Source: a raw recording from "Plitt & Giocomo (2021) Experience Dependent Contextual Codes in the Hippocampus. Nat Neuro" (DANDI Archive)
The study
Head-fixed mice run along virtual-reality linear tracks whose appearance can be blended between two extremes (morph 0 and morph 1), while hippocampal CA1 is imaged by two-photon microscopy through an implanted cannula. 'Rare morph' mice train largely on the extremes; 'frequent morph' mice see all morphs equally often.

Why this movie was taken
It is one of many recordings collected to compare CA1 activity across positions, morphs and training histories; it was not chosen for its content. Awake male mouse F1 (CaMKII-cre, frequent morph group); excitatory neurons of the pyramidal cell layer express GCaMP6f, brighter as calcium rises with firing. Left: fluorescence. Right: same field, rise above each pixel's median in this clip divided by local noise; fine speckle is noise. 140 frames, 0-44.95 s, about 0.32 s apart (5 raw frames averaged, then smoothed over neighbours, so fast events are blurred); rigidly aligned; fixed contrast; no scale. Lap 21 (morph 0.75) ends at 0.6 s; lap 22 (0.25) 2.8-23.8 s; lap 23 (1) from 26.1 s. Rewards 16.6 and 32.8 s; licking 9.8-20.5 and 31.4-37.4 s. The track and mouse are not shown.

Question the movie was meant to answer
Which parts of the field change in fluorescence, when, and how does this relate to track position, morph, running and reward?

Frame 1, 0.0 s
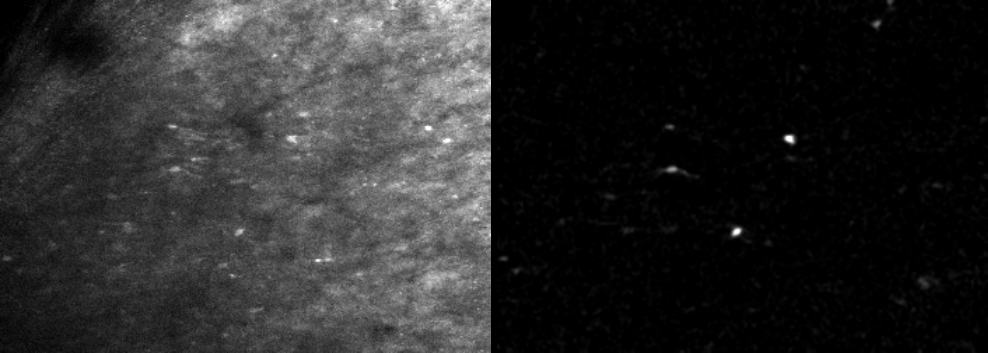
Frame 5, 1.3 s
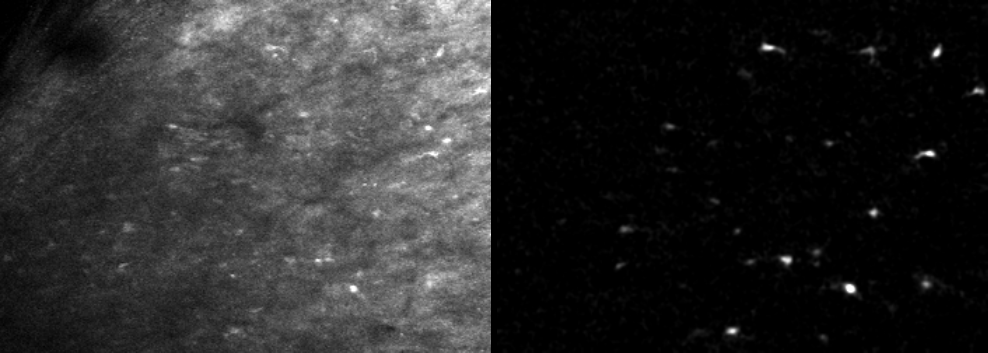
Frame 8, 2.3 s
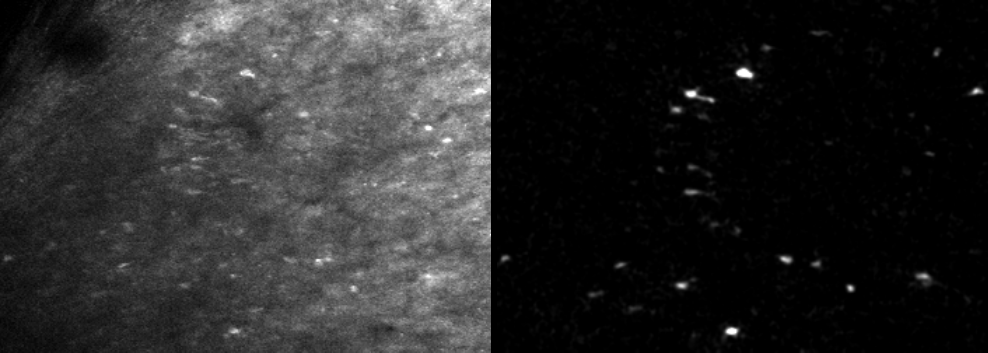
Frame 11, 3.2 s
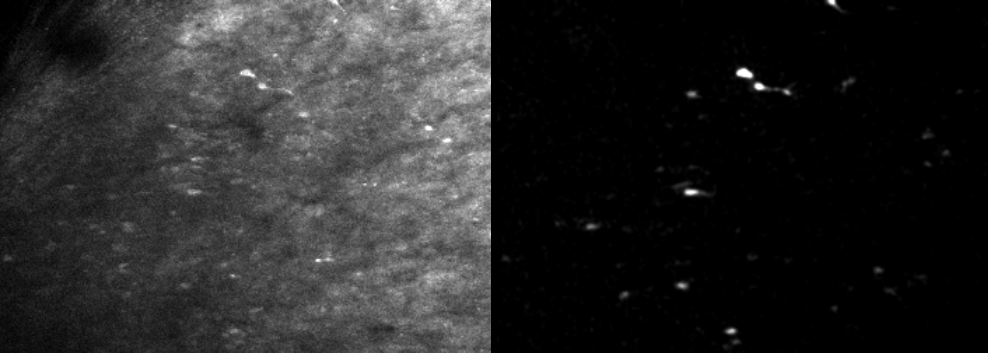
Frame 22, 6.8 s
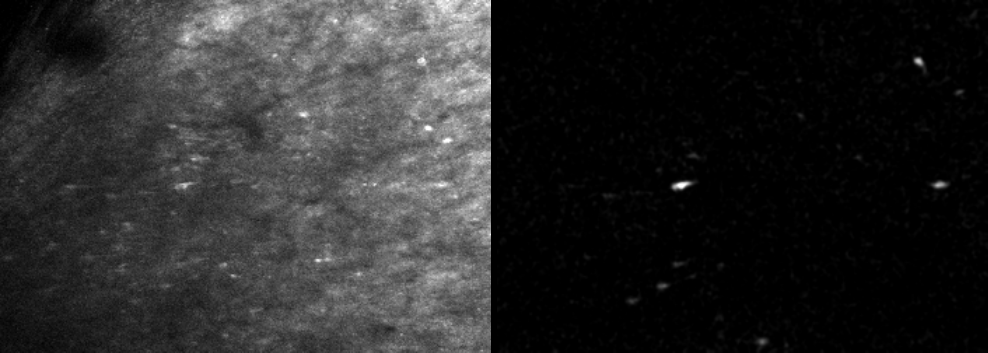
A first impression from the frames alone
A small end-of-lap group fires in the same order in laps 21 and 23 (morph 0.75 and 1) and is missing from lap 22 (morph 0.25). Seen: the upper mid-field soma is lit at 0.0 s and fades as the corner soma rises at 1.0-1.3 s, with the branched upper cell weakly active beside it. At 43.3-43.7 s the same upper soma peaks, then the corner soma rises at 44.0-45.0 s, again with the branched cell faint (44.3, 45.0 s). Both sequences fall late in a lap or just after it and take about 1 s. In the frames around lap 22's end (21.7-24.3 s) neither the corner soma nor this order appears. The notes link only single cells. Inference: this could be an end-of-track sequence specific to morphs above 0.5, which is the kind of remapping the study tests. The upper soma also fires at 8.4-10.0 s and the branched cell at 33-35 s, so the cells are not exclusive to the lap's end. Three laps cannot exclude chance.

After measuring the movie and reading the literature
Some cells repeat near two similar laps' ends
Seven of 145 imaged mouse hippocampal cells were active both just as one virtual lap ended and late in another lap with a similar-looking track, and none of the seven was active at the end of a different-looking lap, which fits ordinary context-dependent place coding but rests on a single repeat in this movie.

CA1 pyramidal cells fire at particular places, and which cells fire depends on how a track looks. The first reader saw three cells light up in the same order around the ends of laps 21 and 23 (morph 0.75 and 1) but not lap 22 (0.25).

The deciding test, all laps of the session aligned to position, cannot be run on this 45 s excerpt, and laps 21 and 23 share no track position near their ends here: the clip opens at 429 cm and stops near 420 cm.

What is seen: 3 of 3 named cells recur, with matching footprints and visible raw changes. Upper precedes corner in 2 of 2 episodes. Neither is active at lap 22's end; a rise at 21.7 s is a neighbour.

What goes against the claim: seven of 145 cells, not three, are active in both windows, 0 of 7 at lap 22's end, but 3.7 are expected by chance (p=0.049; 0.12-0.24 at other thresholds). Order across the seven is not reproduced (tau 0.06), branched and corner cells swap, and the episodes lie 40-50 cm apart, the first mostly just after the lap ended. So an ordered end-of-track sequence is not supported.

What survives is similarity of the active set: best population match 0.26 for laps 21/23 (p=0.006) against 0.02 and 0.01 for pairs with lap 22. It falls to 0.13 without its three strongest cells. Across five clips from four mice, 4 of 5 similar-morph pairs matched (0.26-0.49) and 0 of 9 dissimilar pairs exceeded 0.13; within-clip label permutation gives p=0.037, and consecutive dissimilar laps do not match. However, restricting to strongly active cells lifts the best dissimilar pair to 0.25 against 0.29 here, and narrow lap-end windows cannot test this clip at all. Other clips align within about 1 s of both lap ends; this one does not.

Averaging and smoothing act over a few tenths of a second and cannot create a recurrence 43 s later. Excerpting matters more: it removes most of lap 21, its reward and the end of lap 23.

The simplest reading, inferred, is context-dependent place coding, the stated subject of the study and close to PMC13092332. Chance is a serious rival, and reward place and stopping also differed between laps 22 and 23. That morph is the cause is untested. The source paper could not be opened. Little is left as new: one repeat of near-lap-end activity in similar laps.

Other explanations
Chance overlap among sparsely active cells, about 30%. For: one repeat, windows chosen after seeing it, overlap 7 of 145 only p 0.05-0.24, order no better than chance, overlap 2 against 1.2 in the standard window. Against: population-match p=0.006; highest distant match in the clip; survives removal of the top three cells at 0.13.
Distance or time since reward, stopping or speed near the lap end, about 10%. For: rewards at 380 cm (lap 22) and 258 cm (lap 23), and in lap 22 the mouse stood near 378 cm until about 20 s (record). Lap 21's reward is outside the clip. Not testable here.
A fixed-order end-of-track sequence selective for morphs above 0.5 (the first reader's claim), about 4%. For: upper before corner in 2 of 2 episodes. Against: tau 0.06 over 7 cells, branched/corner order reverses, most lap 21 rises come after the lap ended.
Artefact, about 1%: footprints match and the raw panel shows the events; smoothing acts over about 0.3 s and cannot link events 43 s apart.

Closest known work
Nearest opened: PMC13092332 (Navratilova et al.), passages: CA1 two-photon imaging in mice on VR tracks; field locations of cells active in both environments were essentially uncorrelated in CA1 (r=0.08) and sequences were not preserved across environments. Same: track-dependent cell sets. Differs: familiar versus novel tracks, many laps, no morphs. Left as new here: only that activity near or just after the lap end is included, from one repeat.
PMC8893323 (Plitt & Giocomo 2021), not openable: source of these data and same general theme; not checked for end-of-lap cells.
PMC7282808 (Sanders et al. 2020), opened, passages: theory of remapping as inferred context; reviews morph experiments and says a similar result was later posted by Plitt & Giocomo. Differs: no imaging, no track-end cells.
PMC9065029 (Keinath et al. 2022), opened, passages: CA1 calcium imaging in geometric morph arenas, partly correlated maps, heterogeneous cells. Differs: freely moving, open arenas.
PMC12229891, abstract only: CA1 cells referenced to space or to reward in about equal numbers; supports the reward-distance rival.

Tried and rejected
Circular-shift null for the two windows (overlap p=0.75, match p=0.92): rejected because wrapping makes the clip's first and last frames neighbours and inflates the null (95th percentile 0.51); replaced by cell-identity permutation. These unfavourable values are reported for completeness. Simple 9x9 px traces suggested weak upper-soma activity at 21.7 s; the footprint showed a neighbour. Registration of this field to the same mouse's other movie, with rotation and mirroring: no match. A first robustness script stopped because the clip ends before a narrow lap 23 window; rerun in a check. Not run: the fifth other movie (one lap end only) and whole-session analysis (data not available). Detector check: it finds the match at 6.5 and 30.1 s, similar positions in laps 22 and 23.

